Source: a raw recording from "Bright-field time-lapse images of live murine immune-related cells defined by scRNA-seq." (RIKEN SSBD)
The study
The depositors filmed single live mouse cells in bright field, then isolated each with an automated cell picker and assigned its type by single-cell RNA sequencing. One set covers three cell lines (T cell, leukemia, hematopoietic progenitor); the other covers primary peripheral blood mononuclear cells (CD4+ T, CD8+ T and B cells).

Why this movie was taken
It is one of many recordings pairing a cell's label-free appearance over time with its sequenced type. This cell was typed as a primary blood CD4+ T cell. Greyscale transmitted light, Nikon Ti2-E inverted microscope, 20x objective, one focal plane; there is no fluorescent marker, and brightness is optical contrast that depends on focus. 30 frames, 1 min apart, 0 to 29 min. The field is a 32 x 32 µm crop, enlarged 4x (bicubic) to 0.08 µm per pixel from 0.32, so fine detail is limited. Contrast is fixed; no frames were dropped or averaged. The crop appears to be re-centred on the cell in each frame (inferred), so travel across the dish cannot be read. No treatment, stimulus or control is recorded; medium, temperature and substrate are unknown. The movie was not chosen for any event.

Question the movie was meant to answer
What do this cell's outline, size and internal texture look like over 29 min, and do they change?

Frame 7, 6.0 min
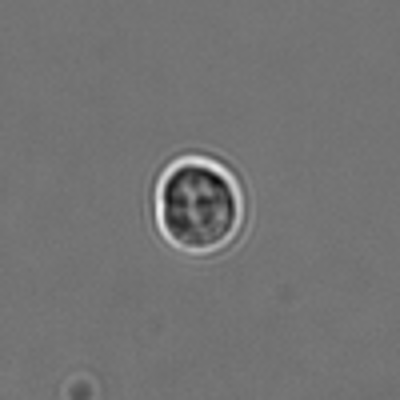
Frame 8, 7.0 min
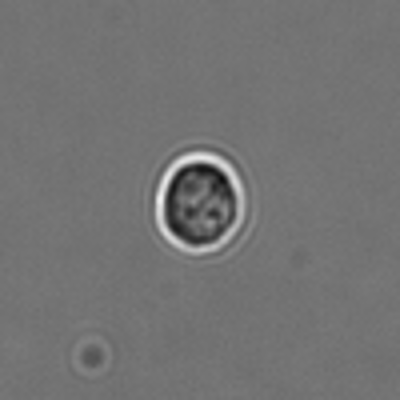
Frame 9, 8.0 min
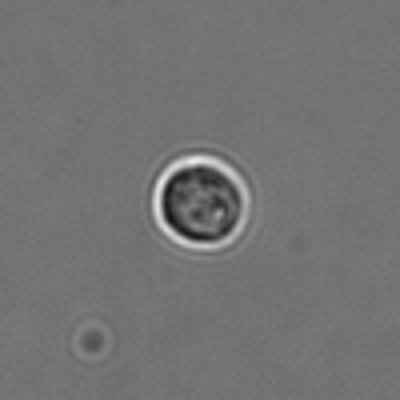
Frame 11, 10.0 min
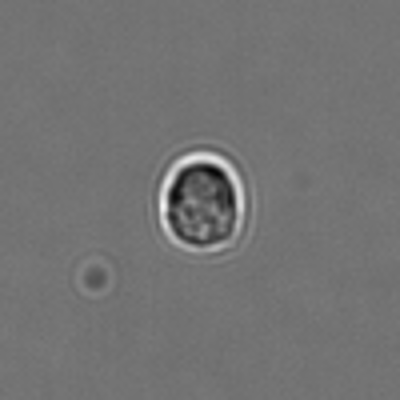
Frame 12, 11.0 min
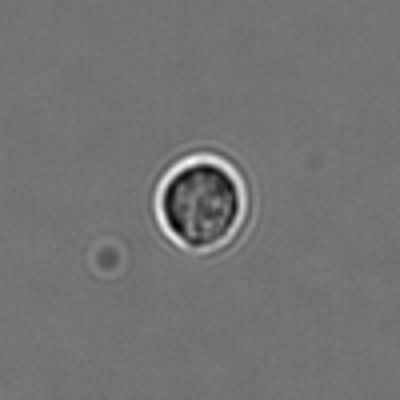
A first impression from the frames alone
The T cell travels in bursts and pauses along one line, not as steady drift with random jitter. Seen: read by eye from the contact sheets, the cell's steps along its main heading between 6 and 21 min are about 2.8, 1.2, 1.1, 3.9, 1.6, 1.5, -0.2, 0.7, 3.3, 4.5, 0.9, 0, 3.2, 4.0 and 2.1 µm per min. Sideways steps stay mostly under 1 µm. The step spread is about 1.5 µm along the heading and 0.7 µm across it, a variance ratio of about 4.5 from 15 steps. The two specks keep a fixed spacing, so they are one rigid reference. Established: steady drift plus thermal motion should give equal spread in both directions, and a free sphere this size near a wall should wander by roughly 2 µm per axis per min (order-of-magnitude estimate). Inference: the cell is hindered sideways and advances unevenly. It could be catching and releasing weak contacts in a gentle flow, crawling intermittently without a resolved lamellipodium, or riding unsteady flow or stage motion. This weakens the notes' 'steady drift' reading without proving crawling.

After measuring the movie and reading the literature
Uneven T cell drift, probably passive
A round mouse T cell moved about 40 micrometres in 22 minutes at an uneven speed and then stopped advancing; separate bursts and pauses could not be shown, and because three of four other moving cells drifted roughly the same way across the image, an outside push is likelier than crawling, though its cause was not tested.

The test that would settle this, comparing neighbouring cells in the same minutes on plate 6, cannot be run: no plate-6 neighbour was available. Cause and mechanism are therefore inferred.

What is seen, in one cell: the crop follows the cell, so I recovered its travel by registering the faint background, which closes in 28/28 checks, with the large speck fixed to about 0.05 µm. The first reader's by-eye steps hold to within 0.4 µm. The cell travels about 40 µm in 22 min, first obliquely, then down the image, and then stops advancing. Its steps vary more along its heading than across: ratio 3.5 for 6-21 min (p = 0.013) and 2.8 overall (p = 0.004). Steady drift plus equal jitter is therefore a poor description. Bursts and pauses are not established: step sizes form one continuous spread without clustering. These tests would catch simulated bursts only about half the time or less at this length, so bursts are unproven, not excluded.

The wider dataset leans away from crawling. Three of four other moving cells, on plates 3 and 7, keep headings of 55-71° (here 85°), and a doublet on plate 1 barely moves. The fourth, 3_94, has no stable heading and speaks against a common drive. The along-heading excess appears in four of four after removing slow trends. I infer that an outside bias carries loosely settled cells unevenly, at about 55%. Three plate-3 cells share slow speed changes (3.3% by circular shift), but their minute steps do not match. After this drift ends, steps are equal in both directions, though the fall in variance has p = 0.085.

Weak, passing contacts remain possible, since sideways wander is below a rough free-sphere estimate. Firm arrest during slow minutes is unlikely: the interior keeps changing (r 0.18), unlike the static doublet (r 0.99).

Could the processing produce this? Re-centring is undone exactly by the registration. Enlargement limits detail, not shifts. One-minute sampling can hide shorter bursts. But the background carries column stripes moving with it in 29/29 steps, typical of a camera pattern. Motion is thus relative to the camera, and stage movement (15%) is not excluded; a shared image heading would fit it too.

No source paper was found. Free floating of suspension lymphoid cells is already published (PMC6706139); only this cell's step statistics are new, and they matter little.

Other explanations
1. Stage or dish motion against a camera-fixed pattern: 15%. For: the reference carries camera-like column stripes, and a shared image heading fits it. Against: the doublet holds to 0.15 µm per step, though only on plate 1; if the plate-3 cells were filmed together, stage motion alone cannot give them steps differing by 5-8 µm, but simultaneity is unknown.
2. Catch-and-release of weak contacts within the drift: 15%. For: sideways spread 0.8-0.9 µm/min is below my estimate of 1.4-2.3 µm for a free 3.3 µm-radius sphere near a wall (order of magnitude, depends on gap and medium); minute steps are private to each plate-3 cell. Against firm arrest: interior texture still changes during slow steps (r 0.18 for 8 steps <1 µm; 0.07 for 11 steps >2 µm) against 0.99 in the static doublet; no two-state step distribution, but those tests are weak.
3. Crawling: 10%. For: small shape changes every minute; net progress on 24 of 29 steps. Against: no lamellipodium resolved; heading roughly shared with 3 of 4 others. Cell 3_94, which visibly changes shape, reverses instead, but it is one CD8+ cell.
4. Chance on top of steady drift: 5%. p = 0.004-0.03 by window; the 6-21 min window was chosen by the first reader. The excess also appears in other cells.
5. Registration or crop artefact: under 1% (28/28 closures).

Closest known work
Nearest: PMC6706139 (opened at search terms): Jurkat suspension cells float freely through the dish during live imaging unless held under an agarose pad (Figure 2A). Same: unattached lymphoid cell moves in a dish. Differs: human line, confocal; the passages read do not analyse step statistics. Left as new: only the step statistics of this cell and the recovery of motion from re-centred crops.
PMC5747518 (opened at search terms): T cells pause spontaneously while crawling in confined channels and lymph nodes, with Orai1 calcium signals. Same: uneven T cell travel. Differs: confined, truly migrating cells.
PMC12137650 (opened at search terms): anisotropic random walk of T cells on wavy surfaces. Same: unequal spread in two directions. Differs: imposed curvature, crawling cells.
PMC11355451 (abstract only): stage relocation causes jitter and drift in multi-sample microscopy; relevant to the stage rival.
PMC4928115 (abstract only): tether breaking makes rolling neutrophils microjump; high shear on a selectin substrate.

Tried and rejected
First speck-centroid script had a sign error giving NaN positions, replaced in a check. Background search limited to 16 px missed fast cells; widened to 45 px. The remaining two-frame closure failures in 7_93, 3_2 and 3_29 are steps whose summed shift exceeds or sits at the edge of that range. One script stopped on a type error after printing its registration and variance results; the rest was rerun in a check. Best-rotation matching of the interior did not beat frames 6 min apart (0.42 v 0.43), so rolling could be neither shown nor excluded. Shared minute pulses between plate-3 cells: tested, not found. One cross-plate pair (3_94 v 7_93) ranked 1/28 on step differences, not unusual among 15 pairs. My first draft counted 4 of 4 shared headings and gave the five-cell concentration weight; 3_94 failed the bootstrap and plate-3 cells are not independent, so this is now 3 of 4 and the probability is lower.

